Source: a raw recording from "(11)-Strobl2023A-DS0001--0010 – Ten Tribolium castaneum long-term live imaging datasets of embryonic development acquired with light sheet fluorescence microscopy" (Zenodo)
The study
The authors imaged ten untreated transgenic red flour beetle embryos by digitally scanned light sheet microscopy, from one direction, during blastoderm formation. Six express only mRuby2-tagged alpha-tubulin; four also express H2B-mEmerald.

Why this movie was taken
It is one recording of this descriptive collection, not chosen for a particular event. It shows one living, dechorionated embryo of the two-colour group, probably double homozygous Gruul #8 (line and colour assignment are inferred). Green: histone H2B-mEmerald (chromatin). Red: mRuby2-alpha-tubulin (microtubules and free tubulin). There is no treatment or stimulus. There are 41 frames, 6 min apart, 0 to 240 min; recording starts about 15-16 h after egg laying (mostly at 20 C), just before the 10th synchronous nuclear division. Scale is about 1.29 µm per pixel. Each frame is a z maximum projection, so depth is lost. The long axis is vertical; which end is anterior and which side faces the camera are unknown. The preview was intensity-adjusted, possibly per time point, so brightness and colour balance are not quantitative. The right side is dimmer, probably from one-sided illumination. Bright stationary surface specks are probably leftover autofluorescent chorion. Time stamp and scale bar are blacked out.

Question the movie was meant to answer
How do nuclei and microtubules change in number, arrangement and appearance over the embryo surface during blastoderm formation, and when and where?

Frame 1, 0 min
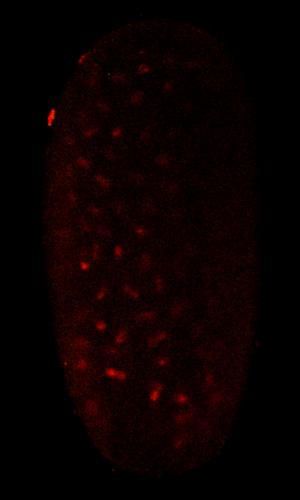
This beetle embryo is still a syncytium: its nuclei share one yolk-rich cytoplasm, and each travels with its own island of cytoplasm and microtubules as an energid. In Tribolium, early nuclei divide in near synchrony without cytokinesis, most energids move outward to the surface, and further rounds of division pack them into a uniform blastoderm before membranes enclose them as cells. Microtubules build each spindle, and their asters help space neighbouring nuclei. With no perturbation, the recording asks when and where these steps occur, using tubulin to report microtubules and H2B to report chromatin.

At present energids are at or near the surface but sparse, seen as separate tubulin patches with wide, uneven gaps. Some patches are compact, while others are elongated or double, especially toward the lower end. The clearest doublets there have two broad lobes about 14 µm apart, so they probably are spindles already well into mitosis, with tubulin concentrated around two separating poles; without chromatin signal one frame cannot fix the stage. Fainter, blurred patches may be energids lying deeper. Free tubulin gives the cytoplasm its weak haze. H2B is almost undetectable, so chromatin cannot yet confirm the nuclei; probably little tagged histone has accumulated, although the display scaling could also hide it.

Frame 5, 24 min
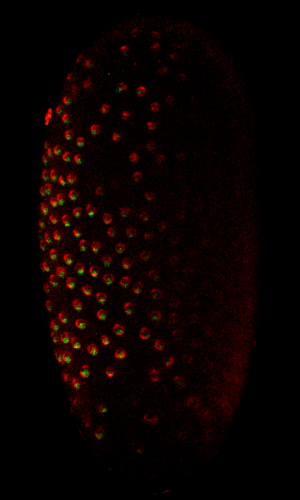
The energids have completed a nuclear division and entered interphase while spreading through the surface layer. By 6 min the lower tubulin doublets had separated into rounded, ring-like daughters, while elongated bodies elsewhere had lengthened or split into pairs, fitting anaphase-telophase spindles; this supports reading the 0 min doublets as already dividing. Because spindles nearer mid-embryo were still stretched when lower daughters were already compact, the division probably swept upward as a fast wave.

From 12 min the daughters round up, and by 24 min tubulin encircles most nuclei, brighter on one side, probably at centrosomal arrays. Their dark interiors fit a re-formed envelope excluding tubulin. H2B now marks chromatin beside or within these rings, probably as tagged histone is imported; its offset changes side between frames, so it need not be nuclear polarity.

Visible nuclei rise from a few dozen to over a hundred, apparently more than one doubling, so deeper energids probably also surfaced. Spacing is more regular, but both poles remain sparse.

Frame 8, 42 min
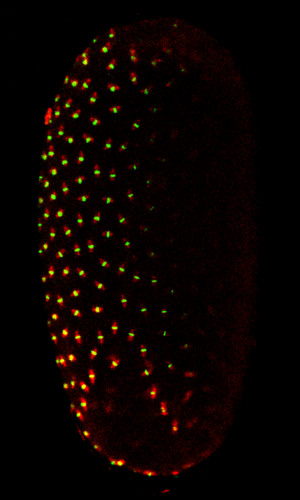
The energids have left interphase and entered the next near-synchronous mitosis, with almost every readable nucleus at metaphase by 42 min. At 30 min H2B fills the nuclei and looks clumpy, while tubulin gathers into caps, often on opposite sides, fitting prophase with separated centrosomes. By 36 min the lower half has compact chromatin on spindles while upper nuclei are still rounded; six minutes later those too carry narrow H2B plates between two tubulin poles. Entry therefore swept upward again, probably as a wave of Cdk1 activation through the shared cytoplasm.

The surface layer also begins to flow. From 36 to 42 min nuclei in the upper half keep their neighbours but are carried about 18-30 µm toward the upper pole, those just below mid-embryo about 10 µm, and the lower ones hardly at all. The layer therefore stretches, as if contracting or relaxing unevenly as it enters mitosis; in Drosophila, metaphase onset is also followed by collective nuclear displacement (PMC3813724).

Lower spindles are still undivided at 42 min, so metaphase there lasts about 6 min or more. Most spindles lie flat in the surface, which should keep both daughters there. Nuclei now also line the lower pole, probably having spread or surfaced.

Condensation concentrates the histone, probably explaining much of the H2B brightening. The 24 min H2B offset was probably largely movement or misalignment between channels, since chromatin is now centred.

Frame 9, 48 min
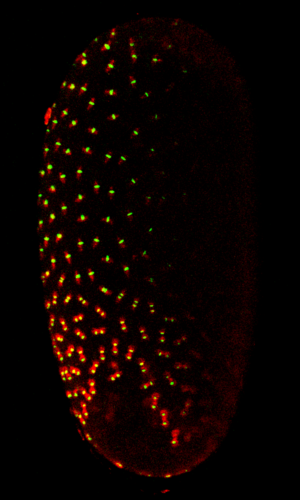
The energids have begun separating their chromosomes, with anaphase sweeping upward from the lower end, while the shared layer flows back toward the lower pole. Every readable H2B plate in the lower half was single at 42 min. Now sister chromatin sets are well apart there, only narrowly split just below mid-embryo, and still undivided plates above. This gradient records the wave's passage: its front crossed roughly 40% of the embryo in under 6 min. It follows the direction of mitotic entry, so exit is probably a delayed response to the same Cdk1 wave, as APC/C destroys securin and cyclin B in turn.

Since 42 min nuclei have been carried down by about 8-17 µm in the upper quarter, about 35 µm around mid-embryo and 13-22 µm below it, reversing the rise seen at mitotic entry. This crowds the lower half and thins the upper half before the new daughters add to the lower density. Because upper nuclei move while still at metaphase, their own anaphase cannot be pushing them; tension passed along the cortex or cytoplasm probably does.

In separated pairs, tubulin forms broad lobes on the outer side of each chromatin set, often bridged between them, fitting late anaphase spindles with growing asters and a midzone. Both sisters usually remain visible in the surface layer, supporting the earlier expectation from flat spindles, while the division axes vary widely. Upper nuclei have kept their plates since 42 min, so their metaphase also lasts at least about 6 min.

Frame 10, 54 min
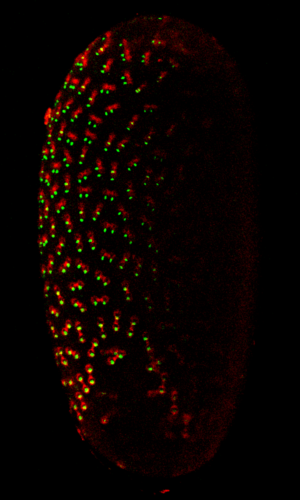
The energids have now left metaphase along the whole visible length while being carried together toward the upper pole. Every readable upper plate has split into two sister chromatin sets, so the anaphase wave crossed the rest of the embryo within this interval. Exit stays graded: upper spindles are still thick rods, whereas lower daughters sit in tubulin rings joined by a narrowing bridge, fitting telophase with a spindle midzone and nuclei that exclude tubulin.

The layer has reversed again. Recognisable pairs keep their neighbours but rise by about 25-43 µm around and just below mid-embryo, and by 10-25 µm in most of the upper half, while the egg outline stays fixed. This is bulk flow rather than migration of single nuclei, probably driven by cortical contraction or relaxation. Since the layer was already swinging at metaphase, falling Cdk1 activity at exit can amplify the motion but is unlikely to be its only trigger. The flow strips energids from the lower pole, so their earlier arrival there was not lasting.

H2B trails below tubulin, most strongly in the upper half, which fits flow between sequential channel exposures and supports the movement explanation for the 24 min offset.

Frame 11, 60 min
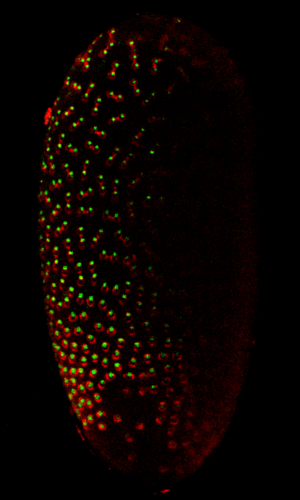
The energids are flowing back toward the lower pole while finishing division. Recognisable pairs keep their neighbours but shift down by only about 5-13 µm near the upper end, about 35 µm around mid-embryo and about 12-25 µm in the lower half. H2B now sits above tubulin where it lay below at 54 min, as expected if H2B is exposed first and the flow has reversed. The previous note's loss of energids from the lower pole was therefore transient, because nuclei now repopulate much of the gap, perhaps with some surfacing from below. This further reversal suggests elastic recoil of the shared cytoplasm or cortex. In Drosophila, collective back-and-forth nuclear movements follow both metaphase and anaphase onset (PMC3813724), and spindle elongation may help push them.

Mitotic exit still runs upward. Lower daughters have lost their bridges, and broader, lumpy H2B lies in open tubulin rings, fitting decondensation in re-formed nuclei. Upper pairs keep compact chromatin and a tubulin midzone, so they remain in telophase. Separated daughters now space out more evenly in the lower half.

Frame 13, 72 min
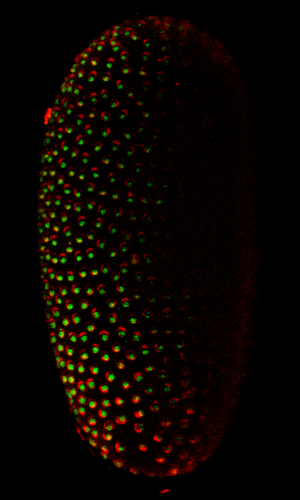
The energids have completed this division and entered interphase along the whole visible length. By 66 min the upper pairs have lost their midzone bridges, and by 72 min broader, lumpy H2B sits within or beside tubulin rings and crescents, fitting decondensed chromatin in growing nuclei with interphase centrosomal arrays. The exit gradient has nearly vanished.

The shared layer is still oscillating. Nuclei kept moving down until about 66 min, then reversed: recognisable groups around and just below mid-embryo rise roughly 30-35 µm, but those near the lower pole only about 5-13 µm. The layer therefore stretches, widening spacing in the lower half and carrying nuclei to the upper pole while the lower one stays populated. Repeated reversal suggests a damped elastic recoil rather than a single rebound, with aster repulsion probably evening out neighbours.

Tubulin lies mostly above H2B in the upper half, as upward flow between exposures predicts. The opposite offset near the lower pole may reflect local flow or true centrosome position.

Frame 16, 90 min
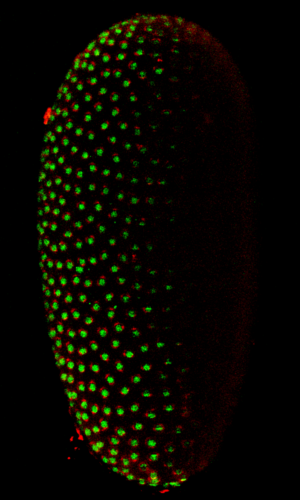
The energids stay in interphase, growing their nuclei and probably preparing for the next mitosis while the surface layer settles. H2B broadens into lobed, clumpy chromatin. Tubulin changes from broad crescents to shorter caps, on opposite sides of many nuclei by 90 min, which fits duplicated centrosomes separating. There is still no field-wide set of metaphase plates or spindles. The lower half is about 42 min past its last visible anaphase, whereas the previous cycle took roughly 30-36 min from anaphase to metaphase, so this cycle is probably lengthening.

Around mid-embryo nuclei rise about 15-20 µm by 78 min, then only a few micrometres per frame. Near the lower pole they drift down more slowly, by roughly 10-15 µm overall, while those between barely move. This divergence fills both poles without division and supports damped recoil. The channel offset shrinks as motion fades, and the opposite offset near the lower pole at 72 min was therefore probably local downward flow.

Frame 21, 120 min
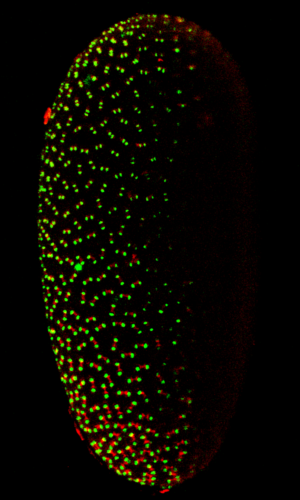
The energids have entered and nearly finished segregating chromosomes in another division, again as a wave rising from the lower pole. Lower-pole H2B turns clumpy at 96 min; by 102 min chromatin is compact on spindles in the lower half while upper nuclei are still rounded. Lower plates stand at 108 min and have split by 114 min, and upper plates split by 120 min. Tubulin now narrows into midzone bridges between the lower sisters, fitting telophase.

Lower anaphase recurs after about 66 min, against roughly 48 min before, which supports the lengthening cycle. Yet the anaphase front still crosses about 40% of the embryo in under 6 min, so probably interphase, rather than wave spread or mitosis, lengthened.

Bulk flow is now slight: lower pairs shift less than about 10 µm at the phase that brought the 54 min surge. Denser nuclei or a firmer cortex may restrain it. Flat spindles leave both sisters at the surface, approximately doubling nuclear density. One mid-embryo H2B body, of ordinary size at 90 min, brightens by 102 min and remains single, possibly a nucleus failing to divide or a polar body.

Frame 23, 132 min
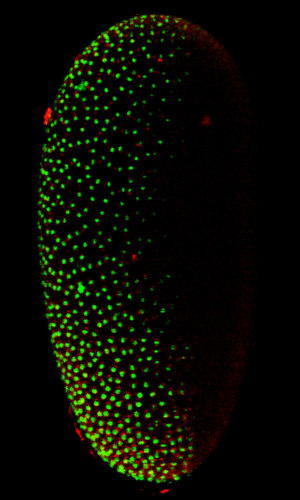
The energids have completed this division and re-entered interphase, with mitotic exit again running upward. Lower daughters trade their midzone bridges for tubulin patches and crescents by 126 min, while upper sisters, only narrowly split at 120 min, are well apart on tubulin bridges. By 132 min most upper bridges have gone or faded too, and broader H2B bodies, ringed by tubulin arcs in the lower half, fit re-formed nuclei decondensing their chromatin.

Bulk flow has returned. From 126 to 132 min nuclei around and just below mid-embryo move down about 30-40 µm, those in the upper quarter only about 15 µm. My 120 min view that flow was slight was therefore premature: the early upward surge was muted, but a downward phase recurs at a similar mitotic stage. It crowds the lower half, adding to the density gained by division.

The bright H2B body travels with its neighbours but becomes lobed rather than splitting cleanly, so it is probably an abnormal, possibly polyploid nucleus, though a carried polar body remains possible.

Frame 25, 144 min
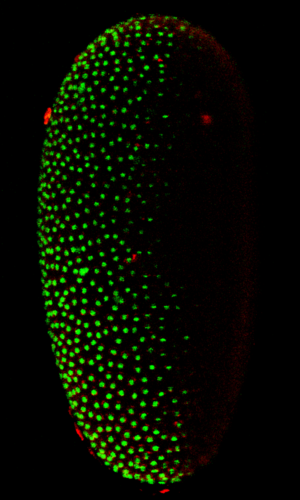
The energids stay in interphase, growing their nuclei while the shared layer recoils toward the upper pole. The irregular bright H2B body just below mid-embryo and its neighbours rise about 10-15 µm in each 6 min step. A looser H2B cluster in the upper quarter and the nuclei around it first drop about 8-13 µm, then rise about 10 µm by 144 min, so reversal came later there. Around mid-embryo the flow turned about 18-24 min after lower anaphase, as in the previous cycle, which supports coupling to a mitotic-exit wave. The recoil relieves crowding in the lower half and refills the sparse upper half without division.

H2B bodies broaden and become lobed, fitting decondensed chromatin in enlarging nuclei, while tubulin crescents and caps persist at many lower nuclei, probably centrosomal arrays. Spacing also evens out, probably through repulsion between asters.

At least two looser H2B clusters elsewhere make a polar body less likely for the bright one; they are probably abnormal nuclei or yolk nuclei near the surface.

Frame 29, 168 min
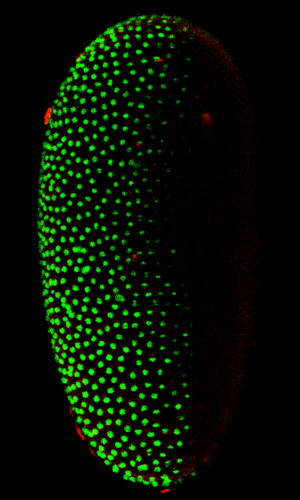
The energids are growing in a long interphase, in a surface layer that has almost stopped flowing. The bright lobed H2B body, which rose about 10 µm per frame before 144 min, and the looser cluster near it now move only about 5 µm at most in 24 min. Lower-half nuclei creep up roughly 10 µm at most, keeping their neighbours and number. No new swing appears, which supports heavily damped recoil tied to mitotic exit.

H2B bodies become broader and more lobed, fitting nuclei that continue importing tagged histone. Tubulin crescents thin to small caps and spots, probably centrosomal arrays, without field-wide spindles. The lower half is now 54 min past anaphase, when the previous cycle already had compact chromatin on spindles there, so interphase has lengthened again. In Drosophila, slowing late cycles reflect a rising nuclear-to-cytoplasmic ratio and Chk1 delaying Cdk1; something similar is plausible here. The irregular bodies persist undivided, fitting abnormal nuclei.

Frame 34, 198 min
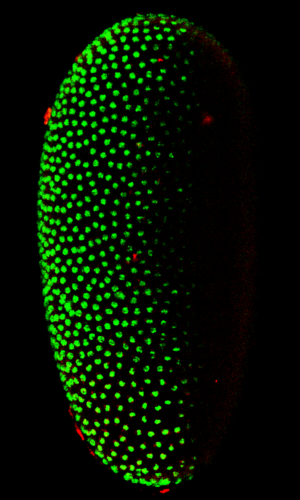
The energids have ended their longest interphase so far, and those near the lower pole are entering a further mitosis. By the background's count this would be roughly the thirteenth division.

Until 192 min nuclei hold their number and neighbours with almost no drift, while a few near the lower pole begin to look clumpier. By 198 min the lowest nuclei carry smaller, compact chromatin overlapped or flanked by tubulin, fitting prometaphase spindles. Just above, H2B is lobed or hollow with paired tubulin spots, fitting prophase condensation and separated centrosomes, while upper nuclei remain broad and rounded. Entry therefore rises from the lower pole again, probably because Cdk1 first crosses its threshold there. No sister separation is visible yet.

Compact chromatin returns to the lower nuclei after about 96 min, against 66 min before, so interphase lengthened sharply. That fits growing checkpoint restraint, though depletion of maternal cyclins or Cdc25 could contribute. The layer is still at entry, as it was before the 114 min anaphase but unlike 36-48 min, when sparse nuclei swung by about 20-35 µm around metaphase; entry-phase flow has therefore been lost as nuclei became denser.

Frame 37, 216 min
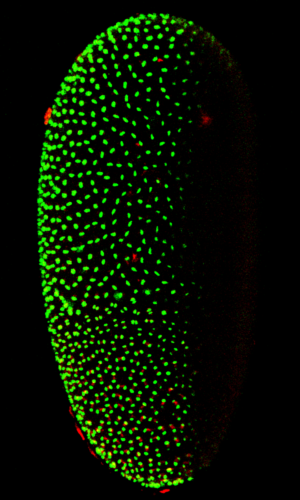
The energids are now segregating chromosomes in this next division, but the wave climbs more slowly than before. By 204 min compact chromatin sits between tubulin poles through the lower third, while mid-embryo nuclei are lobed or hollow, fitting prophase. By 210 min lowest plates have split. At 216 min a sharp anaphase front lies just below mid-embryo: sister pairs beneath it are joined by tubulin midzones, while plates above remain single up to the upper region.

That front advanced only about 15% of embryo length in 6 min, against roughly 40% in under 6 min earlier. The slowing fits stronger checkpoint restraint on Cdk1, as in late Drosophila cycles. Lower anaphase returns after 96 min, so interphase took most of the added time.

Flat divisions nearly double lower-half density with hardly any flow, though the exit swing may still follow. The irregular H2B bodies stay diffuse and undivided while neighbours condense, so they probably skipped this mitosis, favouring yolk or polyploid nuclei.

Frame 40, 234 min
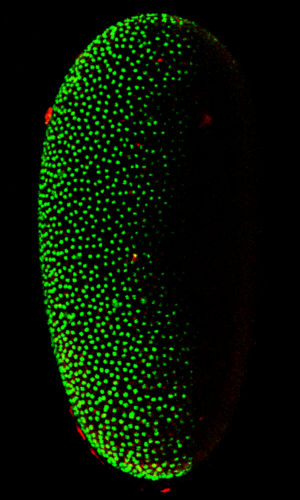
The energids have finished this division along the whole visible length and are re-forming interphase nuclei, closely and evenly spaced. Anaphase did not simply continue upward from the lower front. At 222 min that front has reached about 60% of the embryo's length, but sister pairs have also appeared in a separate zone in the upper quarter, while nuclei between the two zones and at the upper pole are mostly still single plates. By 228 min all have split. So a second focus joined the lower one, probably because Cdk1 activation, and then APC/C-driven exit, ran ahead locally there. The lower front itself advanced only about 20-25% of embryo length in 6 min, faster than its previous step but still well short of the roughly 40% in earlier divisions, so the wave has slowed. In Drosophila, mitotic waves also slow with each cycle (PMC3813724).

Between lower sisters, tubulin midzones shorten and fade, mostly gone by 234 min, about 24 min after anaphase. That outlasts the previous cycle's bridges, so mitotic exit has probably slowed as well. H2B rounds into fuller bodies, fitting decondensation.

Flow stays weak: the irregular, still undivided H2B bodies drift down only about 20 µm in 18 min. By 234 min the lowest nuclei withdraw upward by about 8 µm, slightly compressing the lower half, probably by cortical contraction. Whether membranes enclose nuclei is unknown without a membrane marker.

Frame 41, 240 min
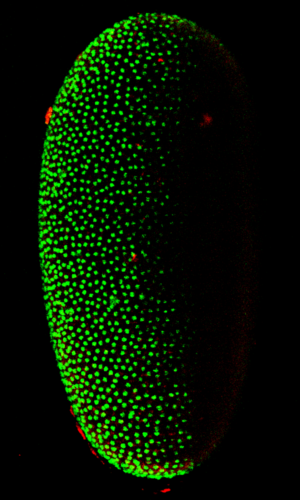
The energids are in early interphase after their fourth recorded division, and the surface layer is starting to recoil toward the upper pole. The irregular H2B bodies, which had been drifting down, now rise about 2-5 µm with their neighbours, while the fixed surface specks stay put. The reversal comes about 24-30 min after anaphase in the lower half, slightly later than the 18-24 min after the two preceding divisions. It is much smaller than those recoils, which carried nuclei up by about 12-34 µm per frame, so the exit-linked oscillation persists but is strongly damped, probably by a denser, firmer cortex.

Nuclear number and spacing hold. Some H2B bodies turn lobed, fitting decondensation, and tubulin is left as faint patches between nuclei, with no clear midzone bridges in the lower half. The irregular bodies remain undivided.

Overall, lower-half anaphase intervals lengthened from about 48 to 66 to 96 min, mostly through interphase, as surface divisions built an increasingly uniform layer. Whether this layer is cellularised remains unknown.

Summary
This beetle embryo is a syncytium: nuclei divide in shared cytoplasm, so mitotic signals and cortical forces can spread between them. Four near-synchronous divisions populated the surface layer. Lower nuclei were in anaphase by about 0, 48, 114 and 210 min, and each division began toward the lower pole, probably carried by Cdk1 activation and then APC/C-driven exit; in the fourth, a second anaphase zone opened in the upper quarter. Intervals lengthened from about 48 to 66 to 96 min, mostly through interphase, perhaps from checkpoint restraint as nuclear density rose.

At each well-resolved division, tubulin changed from paired centrosomal caps to spindles, then midzone bridges, then interphase arrays, while H2B condensed, split and decondensed. Most spindles lay flat, leaving both daughters at the surface. Early energids were sparse, and probable surfacing added to division before 24 min. Layer-wide flow began around metaphase of the second division (up at 36-42 min, down at 42-48 min), carried nuclei up by as much as about 43 µm by 54 min, reversed repeatedly, was confined to mitotic exit in the third division, and was weak in the fourth. By 240 min interphase nuclei were dense and evenly spaced over the visible surface.

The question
The movie answers this partly. On the visible side, nuclei rise from a few dozen tubulin patches (0 min) to over a hundred (24 min), then roughly double in each of three later divisions (48-54, 114-120 and 210-228 min), starting at the lower pole. Spacing evens out between divisions (72-90, 144-168 and 234-240 min), and the lower pole, sparse at 54 min, refills from 60 min. Spindles are clear at 42-54, 102-120 and 198-228 min, and interphase arrays at 24, 72-90 and 132-168 min. Absolute counts, the far and dim sides, early chromatin, depth, anterior-posterior identity and cellularisation remain unresolved. One embryo cannot show variability.

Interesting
1. Every division starts toward the same pole. In the second and third, the anaphase front crosses about 40% of the embryo in under 6 min; in the fourth it covers only about 15-25% per 6 min and a second focus appears in the upper quarter. Other recordings of the collection differ: one embryo starts anaphase at mid-embryo, and another splits its upper half first. A universal pacemaker at one pole is therefore unlikely; local nuclear density or cell-cycle timing could set the origin. In a cricket, cycle length rises with local density (PMC9259616). I am confident of the pattern, not the cause. A Cdk1 biosensor, local warming or cooling, and Chk1 inhibition could test it.

2. The layer swings back and forth around mitosis. In the sparse second division the swings start at metaphase, as collective movements do after metaphase onset in Drosophila (PMC3813724); later ones follow mitotic exit, with final reversals about 18-30 min after lower anaphase. They shrink as nuclei become denser. This could be damped cortical recoil that redistributes nuclei. The motion is clear and its link to mitosis strong, but frames 6 min apart may miss faster reversals and its mechanics are uncertain. Imaging myosin and F-actin at higher speed, laser-cutting the cortex, or inhibiting Rho kinase could separate contraction from spindle pushing.

3. A few irregular H2B bodies move with neighbours but stay diffuse and undivided through the fourth mitosis. They may be polyploid nuclei or yolk nuclei near the surface, tentatively. Full z-stacks, DNA quantification, centrosome labelling and lineage tracking would tell.

